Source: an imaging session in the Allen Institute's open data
# A visual cortex that seems to fall asleep and goes on reporting the screen

Twice in one hour, for about two minutes each time, the primary visual cortex of this mouse changed which of its neurons were active. The animal had stopped moving. The slow waves that accompanied its stillness faded, the deeper neurons grew somewhat quieter, and a small group of cells, unusually common near the cortical surface, began to fire in bursts. Then the mouse stirred and the bursts stopped. The two episodes came half an hour apart and involved largely the same cells.

The sequence resembles rapid eye movement (REM) sleep. No electroencephalogram, muscle or pupil record was available, so "REM-like" is an interpretation throughout. What the neurons did with their input is much more certain. Gratings kept drifting across the screen during both episodes, and the population signalled their direction almost without error.

## The circuit and the experiment

Visual signals from the thalamus arrive mainly in layer 4 of the cortex and pass up to layers 2 and 3, where neurons are selective for the orientation and direction of moving edges. Above them lies layer 1, a mat of dendrites and long-range axons whose few resident neurons are inhibitory. Neuromodulators such as acetylcholine act on all these layers and shift the circuit between waking and sleep.

The mouse, a four-month-old female, expressed the calcium indicator jGCaMP8s in the cell bodies of excitatory and inhibitory neurons alike. Eight planes, each 400 µm square and from 41 to 341 µm deep, were imaged about 9.5 times a second for 63 minutes, yielding 2,320 neurons. Judging by depth, the top plane lies in layer 1 and the bottom one in or near layer 4. "Activity" below means firing inferred from calcium signals, and ΔF/F is the fractional change in fluorescence.

The mouse was head-fixed on a wheel, with no task and no reward. It saw 1,093 gratings, each drifting for 2 seconds in one of eight directions and followed by a second of grey. Some blocks varied contrast from 5 to 80%, and others varied drift rate from 1 to 15 Hz. Six minutes of grey divided the session. The stimulus log ran 20 seconds early and only numbered the gratings, so their timing and their order of direction, contrast and rate were inferred from the neurons' responses. Tuning was strong and stable: for strong, slow gratings, direction explained more than a tenth of response variance in 70% of cells, and 82% of those kept the same best direction in both halves of the session.

The mouse never ran. It only fidgeted, rocking the wheel faster than 1 cm/s for 3% of the time. Head-fixed mice are known to fall asleep often, and to do so with their eyes open (Turner et al., 2020, eLife).

## 1. Stillness draws the neurons into a shared rhythm

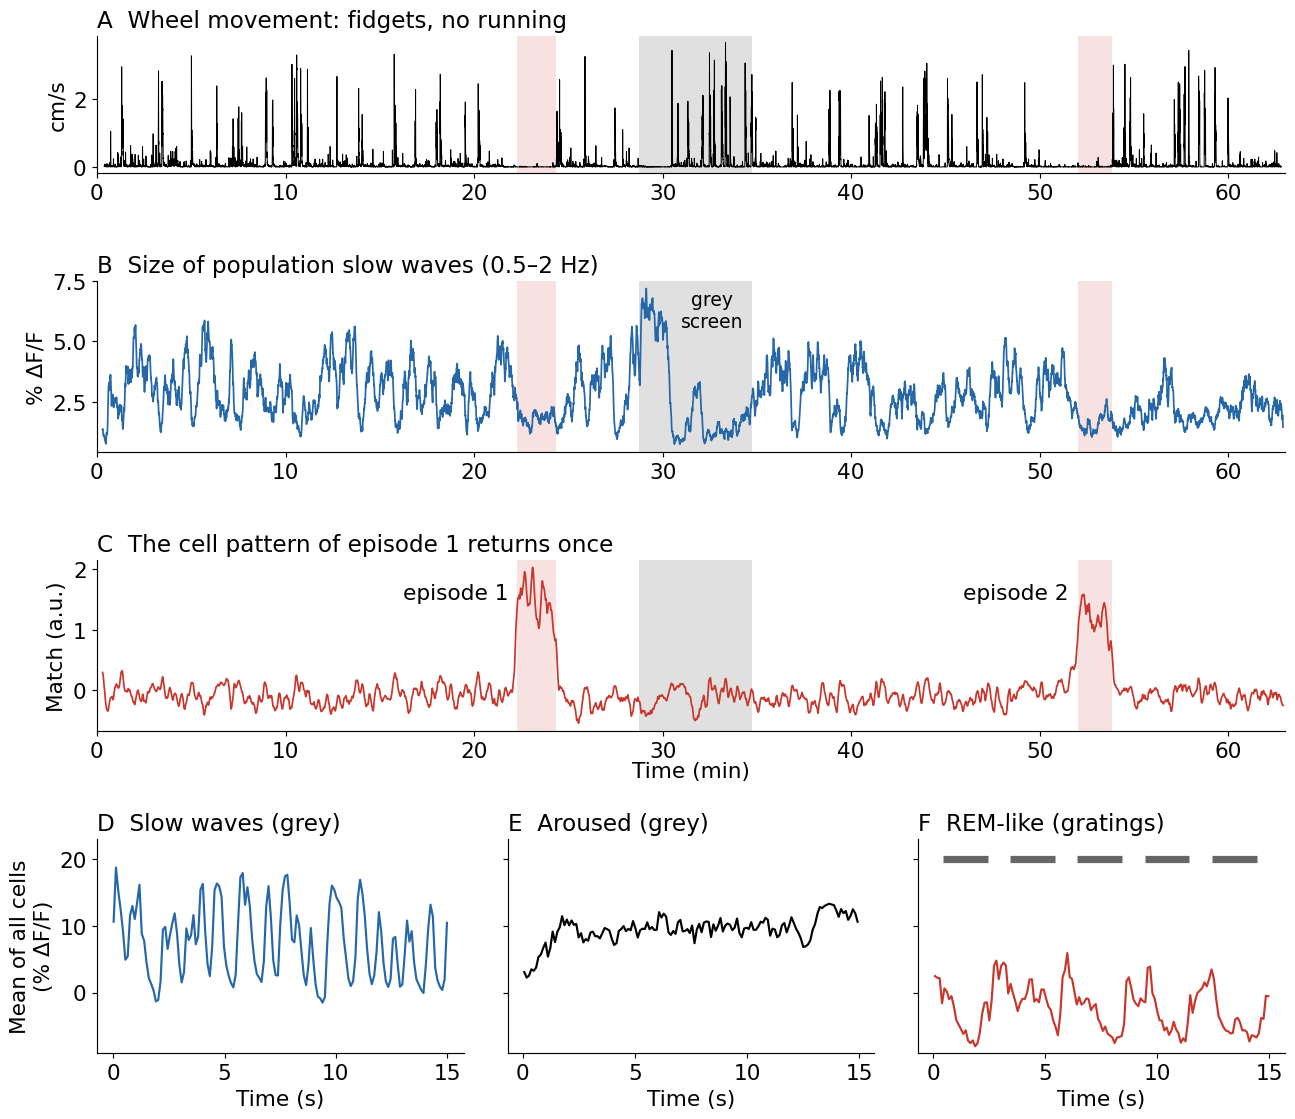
The longer the mouse sat still, the more its neurons rose and fell together (panels A and B). Population waves of 0.5–2 Hz measured 1.9% ΔF/F within 5 seconds of a fidget and about twice that after 40–80 seconds of stillness.

The grey screen exposed the rhythm fully (D). For about 90 seconds the population pulsed 0.9 times a second. Then the waves stopped, the mouse began fidgeting, and power in that band fell elevenfold (E). The average correlation between two cells dropped from 0.096 to 0.031. Light from the surrounding tissue may inflate both values, but it does not explain the threefold drop. Deep cells were the most tightly bound during the waves, with correlations of 0.16–0.18 at 300–341 µm against 0.04–0.05 at 88–133 µm, although image quality also differs with depth.

The waves were nearly indifferent to what the cells encode. Pairs preferring the same direction correlated at 0.112, and pairs preferring perpendicular directions at 0.104. That excess exceeded every shuffle of preferences, and a similar one remained after arousal. Like-tuned cells therefore form faint, persistent groups beneath a much larger common rhythm.

The likely source is the alternation of active and silent network states seen in drowsiness and non-REM sleep. Electrical recordings from mouse visual cortex likewise find that oscillation strongest in deeper layers (Senzai et al., 2019, Neuron).

## 2. Twice the rhythm gives way to a state that favours the same cells

At minutes 22 and 52 the link between stillness and slow waves broke. The wheel stayed almost motionless, yet the waves shrank to about half their preceding size (B and F above). These episodes lasted roughly 125 and 107 seconds. They filled the later part of the two longest still periods of the session, 215 and 234 seconds, and each ended within a few seconds of a fidget. The pattern of cells that marked the first episode reappeared in the second and nowhere else (C above).

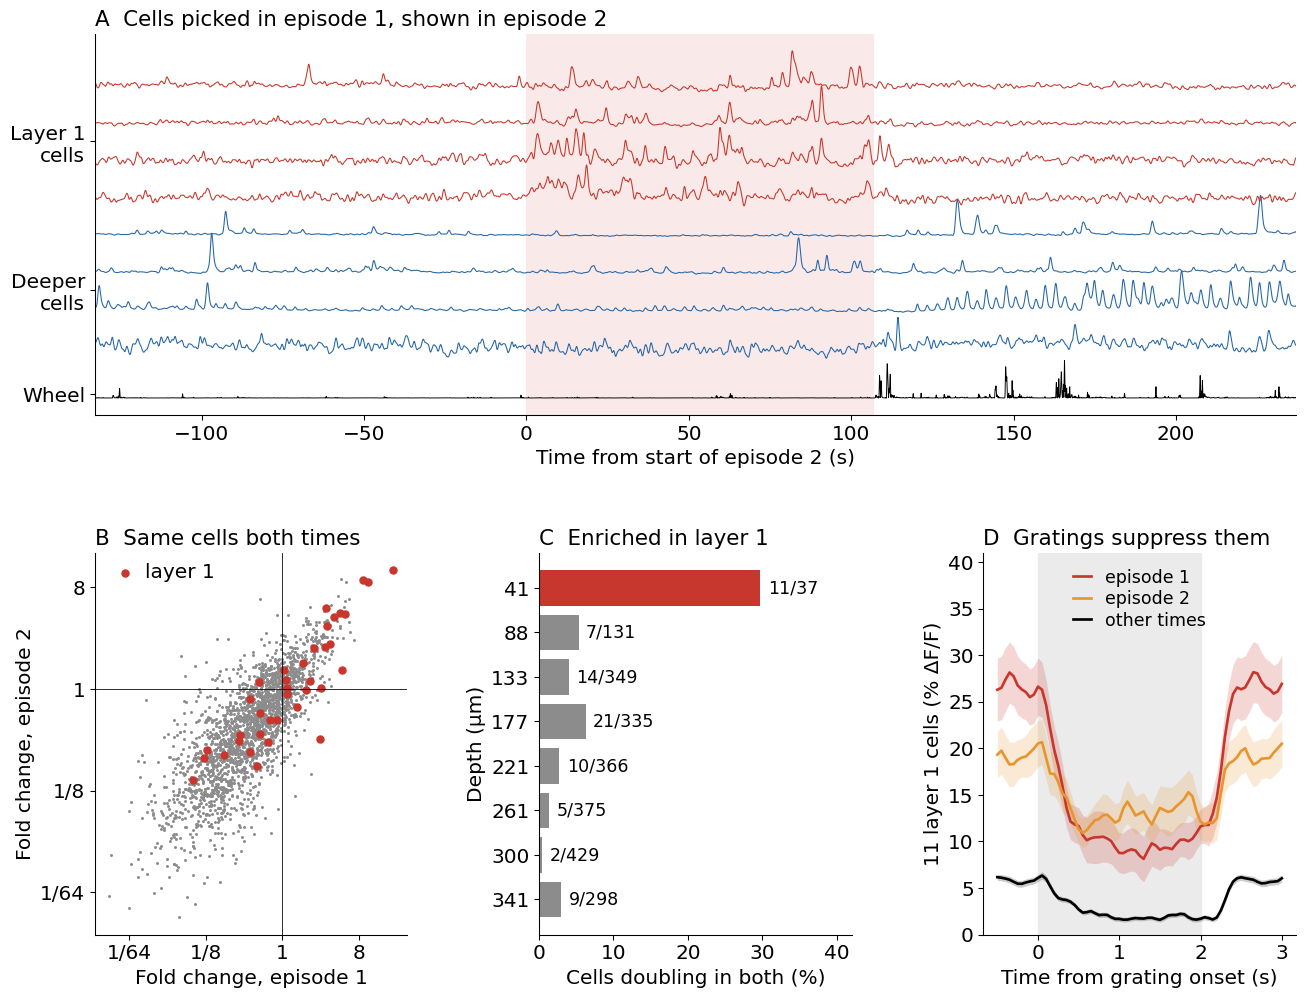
Taken at face value, summed activity fell to 61% and 66% of its level for the same gratings at other times, and 44% of cells lost at least half their activity in both episodes (B).

Much of that decline is probably optical. Blood volume rises greatly in REM sleep (Turner et al., 2020), and blood absorbs light. Here the resting fluorescence of the median cell sagged by about 5% ΔF/F, unevenly across the field, and a lowered baseline hides small calcium events. That sag alone would make normal firing read as 64–79% of normal. Measured from each cell's lowered baseline, summed activity in the two episodes was 92% and 82% of normal, and only 11% of cells lost half their activity both times. Fast fluorescence fluctuations likewise shrank by a modest 16–21% in the median cell. Some of the sag may itself be lost steady firing, so the true decline probably lies between a tenth and a third.

The cell-by-cell pattern is firmer. A cell's change in the first episode predicted its change in the second with a correlation of 0.77 (B). Pairs of ordinary stretches of the same length gave a median of 0.03 and never more than 0.36. Repeated dimming could mimic such agreement, but it was still 0.74 once location and local dimming were allowed for.

This was a separate state from ordinary drowsiness. How a cell responded to arousal said almost nothing about how it behaved in the episodes (rank correlation 0.05 or less). Nor was it a slow loss of focus, since the planes ended the session within 1 µm of where they began.

In sleep verified by electroencephalogram, layer 2/3 pyramidal cells of sensorimotor cortex are less active in REM than in slow-wave sleep, while parvalbumin inhibitory cells are more active (Niethard et al., 2021, Journal of Neuroscience). A similar shift towards inhibition could be at work here.

## 3. A minority rich in layer 1 cells switches on

During the episodes 79 neurons, or 3.4%, more than doubled their activity both times. Pairs of ordinary stretches typically produced 2 such cells, and at most 28. Cells that doubled in the first episode were a median 2.6 times more active than usual in the second. Their transients are plain in the raw fluorescence (A, red traces), and dimming by blood could not produce them.

Such cells were ten times as common in layer 1 as below it (C). There, 11 of 37 cells doubled, or 30%, against 3% of all deeper cells and just 2 of 429 at 300 µm. Layer 1 has so few neurons, however, that 68 of the 79 lay beneath it, mostly at 88–177 µm. Summed activity in layer 1 rose 1.8-fold, although a few of its cells lost half their activity both times. With the dimming allowed for, activity was about unchanged at 88–177 µm and fell by 8–28% in the planes below.

The 79 cells burst together, for one to two seconds at a time. With the average grating response set aside, their mutual correlation rose from 0.06 outside the episodes to 0.13–0.15 within them, while other cells stayed near 0.06. Some of that rise may simply reflect their larger signals.

Gratings held these cells down (D). Of 35 group bursts, 24 peaked in the one-second grey gaps, which made up only a third of the time. The 11 layer 1 cells were 17 percentage points of ΔF/F brighter in the gaps than late in the grating during the first episode, and 6 points brighter during the second. The group as a whole dipped only for gratings of 4 Hz or faster, which happened to make up two thirds of those in the episodes and which also suppress the wider population.

The group averaged 3.4 times its usual activity. It was most active early in each episode, had waned to 2.3 times by the last 20 seconds, and dropped to 0.7 times when the mouse stirred. The population as a whole seemed slower to recover, remaining near 70% of normal 6 to 26 seconds afterwards, but the tissue was then still dim.

Acetylcholine is a plausible driver. It is abundant in cortex during REM sleep. When stimulation of its source in the basal forebrain strongly activates mouse visual cortex, nicotinic receptors excite layer 1 cells and VIP-expressing interneurons, and excitatory cells are suppressed (Alitto and Dan, 2013, Frontiers in Systems Neuroscience). VIP cells are also suppressed by high-contrast gratings (Millman et al., 2020, eLife). It is a guess that the deeper members of the group include VIP cells, because nothing here identifies their type.

## 4. The direction code survives the episodes

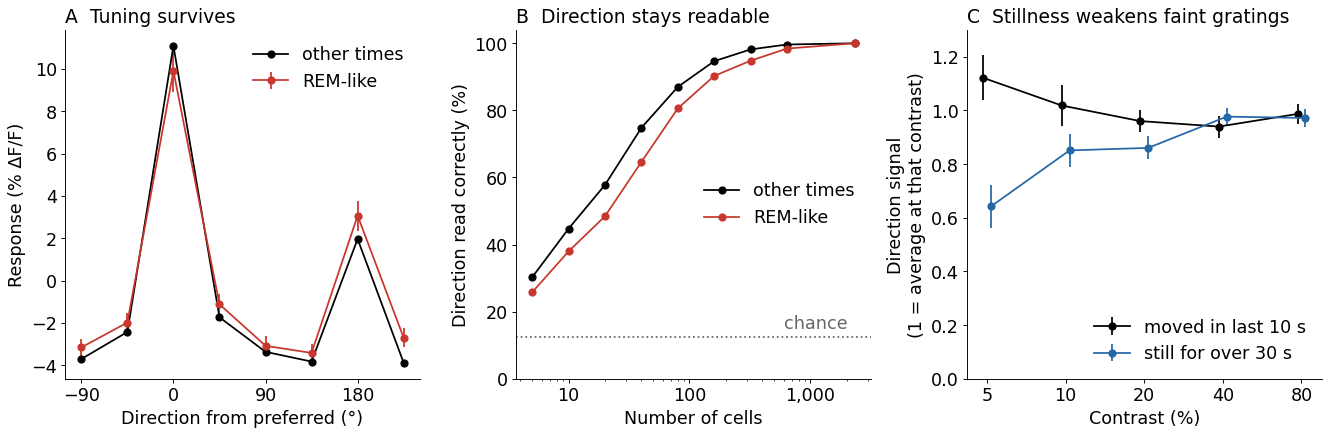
The REM-like cortex remained a good visual cortex. Neurons largely kept their preferred directions and the shape of their tuning (A). The part of the population response that distinguishes one direction from another retained 84% of its usual size (95% interval 79–90%). It was intact at 88–177 µm, at 98–106%, and reduced at 221–341 µm, to 73–84%.

Linear readouts that had learned only from trials outside the episodes named the correct direction for at least 72 of the 76 gratings shown within them, and the best for all 76. Chance is one in eight, and mismatched labels gave 12%. Even the diffuse fluorescence around the cells gave 70 correct answers.

Smaller groups revealed a modest cost (B). Twenty randomly chosen cells were right on 48% of episode trials, against 58% at other times with matched drift rates. Eighty cells gave 81% against 87%, and 160 cells gave 90% against 95%. The episodes thus raised the number of neurons needed for a given accuracy by up to about a factor of two.

The eye facing the screen was almost certainly at least partly open, and the thalamus must have kept relaying its signals. If this was sleep, whatever disconnects a sleeper from the visual world did not erase direction at this first cortical stage. Human auditory neurons similarly keep selective responses in REM and non-REM sleep (Hayat et al., 2022, Nature Neuroscience). None of this shows that the mouse perceived the gratings.

## 5. Slow-wave stillness weakens responses to the faintest stimuli

The episodes contained only strong gratings, but the ordinary swings between fidgeting and stillness spanned all contrasts. The population was very sensitive overall, identifying 105 of 110 gratings at just 5% contrast.

That sensitivity depended on state (C). After more than 30 seconds of stillness, the direction signal at 5% contrast was 57% of its size in the 10 seconds after a fidget (30 and 36 trials; p = 0.002 against time-shifted states). Both contrast blocks showed the loss, at 51% and 61%. The figure was 84% at 10% contrast, and at 40 and 80% contrast there was little or no loss. Readout of the faintest gratings from 160 cells fell from 88% to 74%, a borderline difference. For strong gratings in the drift-rate blocks, the still cortex was if anything easier to read, at 91% against 83% with 80 cells.

Stimulus and rhythm appear to compete. During long stillness, population fluctuations unrelated to the grating measured 5.1% ΔF/F at the lowest contrast and 2.4% at the highest. Strong input probably holds the network out of its silent phases, whereas weak input is interrupted by them. A smaller pupil or a drooping eyelid could also weaken faint stimuli, and neither can be excluded.

## 6. Arousal favours the deepest cells and gives little warning of movement

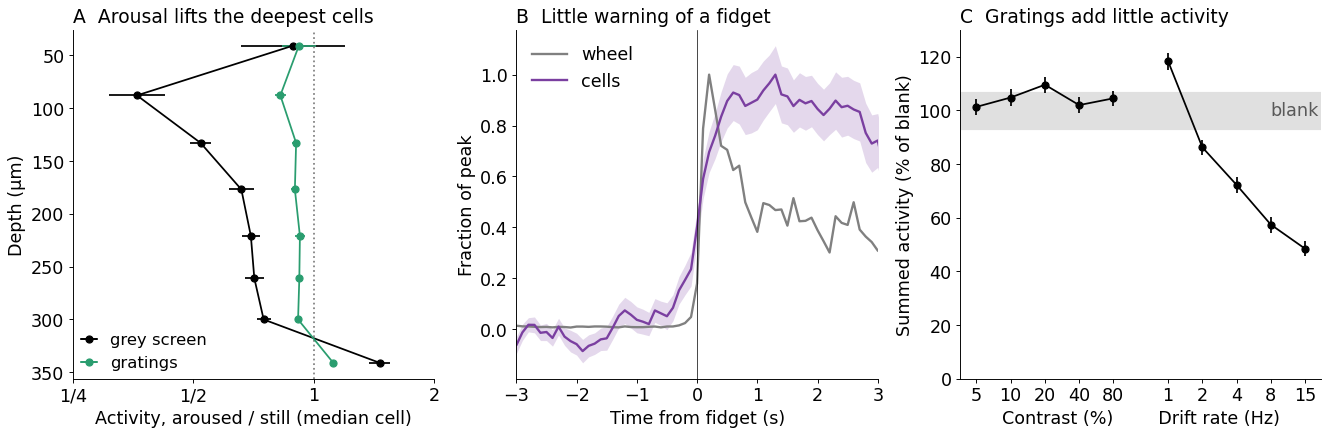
Arousal lowered activity through layers 2 and 3 and raised it in the deepest plane (A). When the slow waves ended on the grey screen, the median cell between 88 and 300 µm fell to 0.66 of its former activity, and at 88 µm to 0.36. At 341 µm the median cell rose to 1.46. That was a single transition, but a weaker version recurred throughout the gratings. In motionless trials just after a fidget, the two depth ranges stood at 0.91 and 1.12 of their levels in long stillness, a gap that no time-shifted control matched.

The 78 fidgets that followed at least 10 quiet seconds excited 14% of cells and suppressed 18%, against under 1% each on average at shifted times. Excited cells made up 41% of layer 1 and 31% of the deepest plane, but only 11% of the planes between. One guess is that arousal arrives by two routes, through the thalamus into layer 4 and through long-range axons into layer 1. The deep effect rests on one plane, however, and small shifts of the brain with posture could contribute.

The movement-sensitive cells began to change only about 0.3 seconds before a fidget, when the wheel was already starting to creep (B). Slow waves were undiminished 1–3 seconds beforehand and shrank by a quarter afterwards. These neurons mostly accompany movement and show no long build-up to it. One exception was the long grey-screen bout, whose waves stopped about 5 seconds before the wheel moved.

## 7. Gratings redistribute activity, and fast ones reduce it

For all the information they carried, the neurons were collectively hardly busier over the 2 seconds of a grating than during a blank screen (C). Across a sixteenfold range of contrast, summed activity stayed at 101–110% of the level in 26 blank trials, a reference itself uncertain by about 7%. Tuned cells rose for their preferred direction and fell for most others. Activity was also redistributed in time: at 80% contrast it surged to 160% of blank for the first half second, then settled at 87%.

Faster drift tipped the balance. Summed activity was 118% of blank at 1 Hz, somewhat more than the same grating drew in the contrast blocks, but 72% at 4 Hz and 48% at 15 Hz. When a 15 Hz grating ended, it rebounded briefly to about 170%. At 8 Hz, 41% of cells fell significantly below their pre-grating level and only 10% rose. Raw fluorescence declined in the same order, and the decline appeared in both blocks and in both still and recently moving periods. Direction nevertheless remained perfectly readable at 15 Hz.

A likely explanation is that fast gratings recruit broadly tuned inhibition while exciting only a few cells. The grey screen in this animal was also a busy baseline, with plenty of internally generated activity for a stimulus to suppress.

## What this session supports

In one mouse, one column of visual cortex passed through three distinguishable states. Slow-wave stillness bound its cells together and weakened responses to faint stimuli. Arousal loosened them and favoured the deepest plane. Two REM-like episodes modestly quietened the deeper planes and activated a reproducible minority in which layer 1 was heavily over-represented. The wheel alone would have classed the first and third states together as rest.

Sleep staging and cell identities are missing, and both episodes fell within drift-rate blocks, so a role for those stimuli in bringing them on remains open. Through all three states, the neurons that preferred a direction of motion went on signalling it.

